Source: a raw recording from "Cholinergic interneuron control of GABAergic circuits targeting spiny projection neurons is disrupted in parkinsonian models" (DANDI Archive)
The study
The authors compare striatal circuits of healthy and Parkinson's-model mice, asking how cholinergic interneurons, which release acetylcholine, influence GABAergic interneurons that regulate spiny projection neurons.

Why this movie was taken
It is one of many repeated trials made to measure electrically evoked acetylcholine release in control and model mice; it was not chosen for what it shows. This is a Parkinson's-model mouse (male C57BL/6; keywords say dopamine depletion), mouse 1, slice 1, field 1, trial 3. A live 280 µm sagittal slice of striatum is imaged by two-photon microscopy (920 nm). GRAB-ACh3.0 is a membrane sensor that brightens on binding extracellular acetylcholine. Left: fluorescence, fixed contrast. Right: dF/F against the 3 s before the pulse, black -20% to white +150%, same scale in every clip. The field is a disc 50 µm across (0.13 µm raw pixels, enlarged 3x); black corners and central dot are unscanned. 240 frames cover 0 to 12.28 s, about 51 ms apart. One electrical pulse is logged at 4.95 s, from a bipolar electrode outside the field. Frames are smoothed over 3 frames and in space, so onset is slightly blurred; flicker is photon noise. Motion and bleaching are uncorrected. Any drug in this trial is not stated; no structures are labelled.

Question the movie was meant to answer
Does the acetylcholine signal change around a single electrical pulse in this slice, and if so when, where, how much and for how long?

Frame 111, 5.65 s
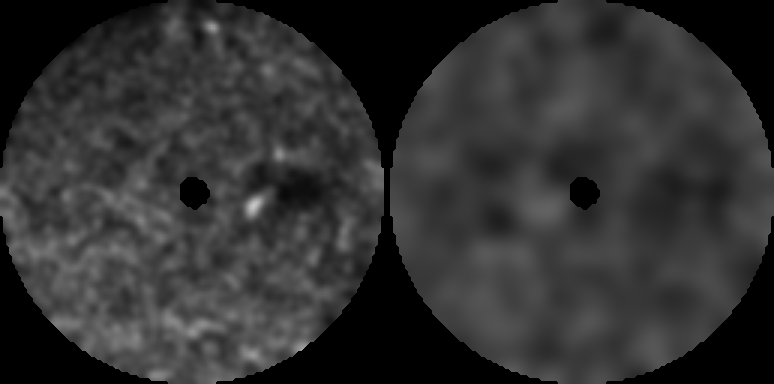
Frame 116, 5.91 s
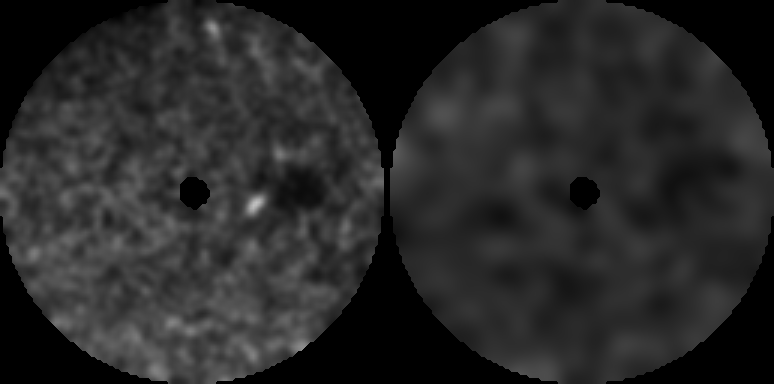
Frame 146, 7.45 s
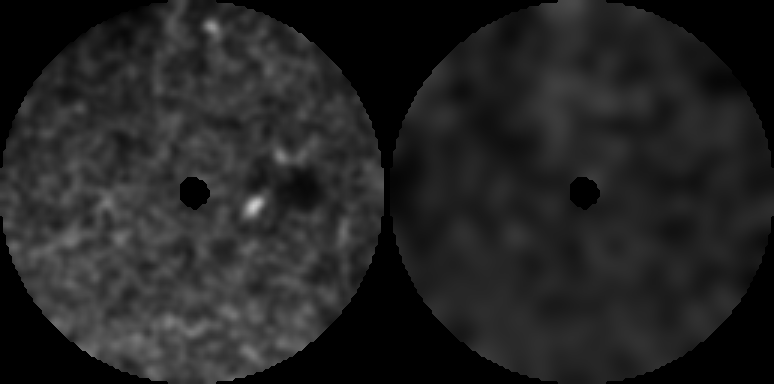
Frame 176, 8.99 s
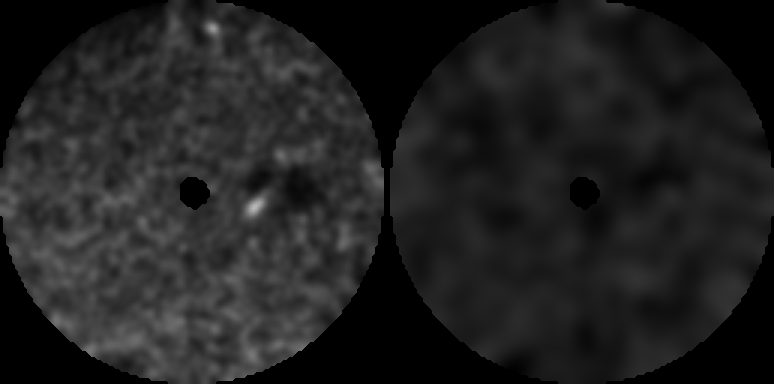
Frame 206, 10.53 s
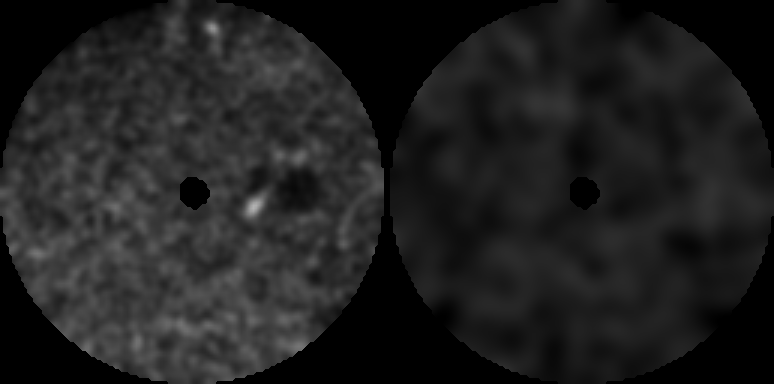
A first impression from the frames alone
Small field-wide acetylcholine-like transient about 3.1-3.2 s after the stimulus, with no logged pulse. Seen (notes' field averages): GRAB-ACh3.0 rises from about 1% to about 8% above baseline within about 0.15 s near 8.17 s, then returns to baseline by about 8.6 s. The decay constant of 0.2-0.25 s is close to the evoked 0.3 s, at about a fifteenth of the size. The contact sheets show only its late part, as weak broad brightening at 8.38 s. Known: cholinergic interneurons often fire spontaneously in slices, and dopamine normally inhibits them through D2 receptors. Inference: several interneurons with overlapping arbors may have fired together without a stimulus. If so, this slice produces spontaneous cooperative release, which would matter for tonic drive to nicotinic receptors on GABAergic interneurons after dopamine loss. It is one event in one trial, so a focus or illumination change remains possible.

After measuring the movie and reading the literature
A small acetylcholine-like pulse without any logged stimulus
In one trial in a brain slice from a Parkinson's-model mouse, an acetylcholine sensor brightened briefly by about 6-7% with no stimulus logged, more at one side of the field, as would be expected if nearby fibres released a little acetylcholine on their own.

Cholinergic interneurons fire by themselves in slices, so an acetylcholine sensor might sometimes brighten without a stimulus. Does this trial show that? The tests that would prove it, sensor block and tetrodotoxin, cannot be run on these clips, so what follows is indirect.

The event is real in the pixels, once, in 1 of 6 movies. About 3.2 s after the pulse the field mean climbed from under 1% to 7.5% within about 0.2 s and was gone by 8.6 s, 8-9 noise SDs above the rest of the trace. Its upstroke overlays the evoked response; its decay looks slightly faster, but bleaching makes that uncertain. Smoothing over three frames could not create a transient of about ten.

It reaches nearly all the field, but unequally: 8.9%, 6.5% and 2.0% in the top, middle and bottom thirds. A laser or detector gain change would be equal in fractional terms, and uniform stray light equal in absolute terms; the gradient is present in both. The image neither shifted nor lost structure. Against my reading: the event does not follow the evoked map, a uniform increment fits it slightly better than a scaled evoked map, and the key comparison with unresponsive tissue is too noisy to decide.

None of the five other movies repeats the field-wide form, though it would have been detected. One of five contains something related. In another Parkinson's-model mouse, 1.3 s before its pulse, a patch beside a cell-body-like profile brightened by about 28%, faded over about 10-16 um and lasted about 0.45 s. It reached 10.2 SDs, against 4.5 for negative-going peaks, without local movement. Local unstimulated transients therefore occur in this preparation, although this one is smaller in extent and may not be the same kind.

My reading, at about 70%, is spontaneous acetylcholine release strongest toward the top of the field. Acetylcholine and interneuron axons are inferred. That several cells fired together is untested, and unnecessary, since one activated interneuron reliably releases acetylcholine onto this sensor in slices. Dopamine loss is untested: clear events in 2 of 4 model movies and 0 of 2 controls separate nothing. A delayed effect of the pulse is not excluded.

The source-paper passages read describe only evoked responses, averaged over three trials. The nearest paper I opened, PMC13174615, already cites spontaneous acetylcholine events in striatal slices, from a study I could not open. What is left as new is an example in Parkinson's-model tissue: a new case of a known kind. Counting such events across all trials, control against model, would be the worthwhile next step.

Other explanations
1. Laser, detector gain or stray light (about 0.12). For: one event; a uniform increment fits slightly better than a scaled evoked map; unresponsive tissue is undecided. Against: a pure gain change gives no gradient in dF/F and a uniform light offset gives none in dF; both gradients are present. Under the stated spiral scan, a brief blip would be radial. Uneven stray light with this time course is not excluded.
2. Focus or tissue movement (about 0.08). For: could give a gradient. Against: no lateral shift, no change of fine structure, fast rise with decaying return. Axial position is not measured directly.
3. Weak unlogged stimulus or an electrical disturbance (about 0.05). The pulse log is the only evidence; the gradient differs from the evoked one.
4. Delayed effect of the pulse 3.2 s earlier (about 0.15, within the release explanation). Not excluded. No field-wide equivalent after the pulse in 0 of 5 others, and the focal event preceded its pulse.
5. Several interneurons synchronised because of dopamine loss (about 0.08 as the specific cause). Nothing here tests it.

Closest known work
Nearest opened: PMC13174615 (passages) says slice imaging of ACh and dopamine release revealed spontaneous ACh events with 3-4 times smaller spread than the following dopamine release, citing Liu et al. 2022. Same: spontaneous ACh events in striatal slices. Left as new: only an example in a Parkinson's-model slice.
PMC9081985 (Liu et al. 2022): tried, not in the open collection; its rates, sizes and conditions were not checked.
PMC10611775 (opened by passages): repeated activation of one interneuron reliably released ACh onto GRAB-ACh3.0 in striatal slices; spontaneous dopamine events in slices; ACh waves in live mice. Differs: its slice ACh release was evoked.
PMC7547109 (passages): spontaneous interneuron firing and mutual inhibition in parasagittal slices; no ACh imaging in the passages read.
PMC11616140 (passages): acetylcholine in parkinsonian mice in vivo; no matching slice event in the passages read.

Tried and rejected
Pixelwise separation of gain from evoked-map patterns: inconclusive. Split-half fine map: null, though the same test recovers the evoked map at r = 0.81. Onset order by radius: too noisy. Candidates in rec_16208120 at 8.73 s (z 3.6) and rec_16208078 at 7.04 s (z 1.9): dropped, because local template peaks there (5.0, 5.2) do not exceed negative-going ones (5.6, 5.6). In this movie the local peak is 7.4 against 4.5 negative. The bump at 0.3 s sits on start-up decay and was not pursued.
Processing: the 1-2-1 smoothing spreads a one-frame glitch over only three frames, whereas this lasts about ten; it does blur the onset, equally for the evoked response. Measurements used the fluorescence panel, not the dF/F panel, at 8-bit depth with a fixed linear contrast. There is no projection. Raw frames 242-266 were not in the clip. Uncorrected bleaching slopes the baseline and affects amplitude and decay, but cannot make a rise.

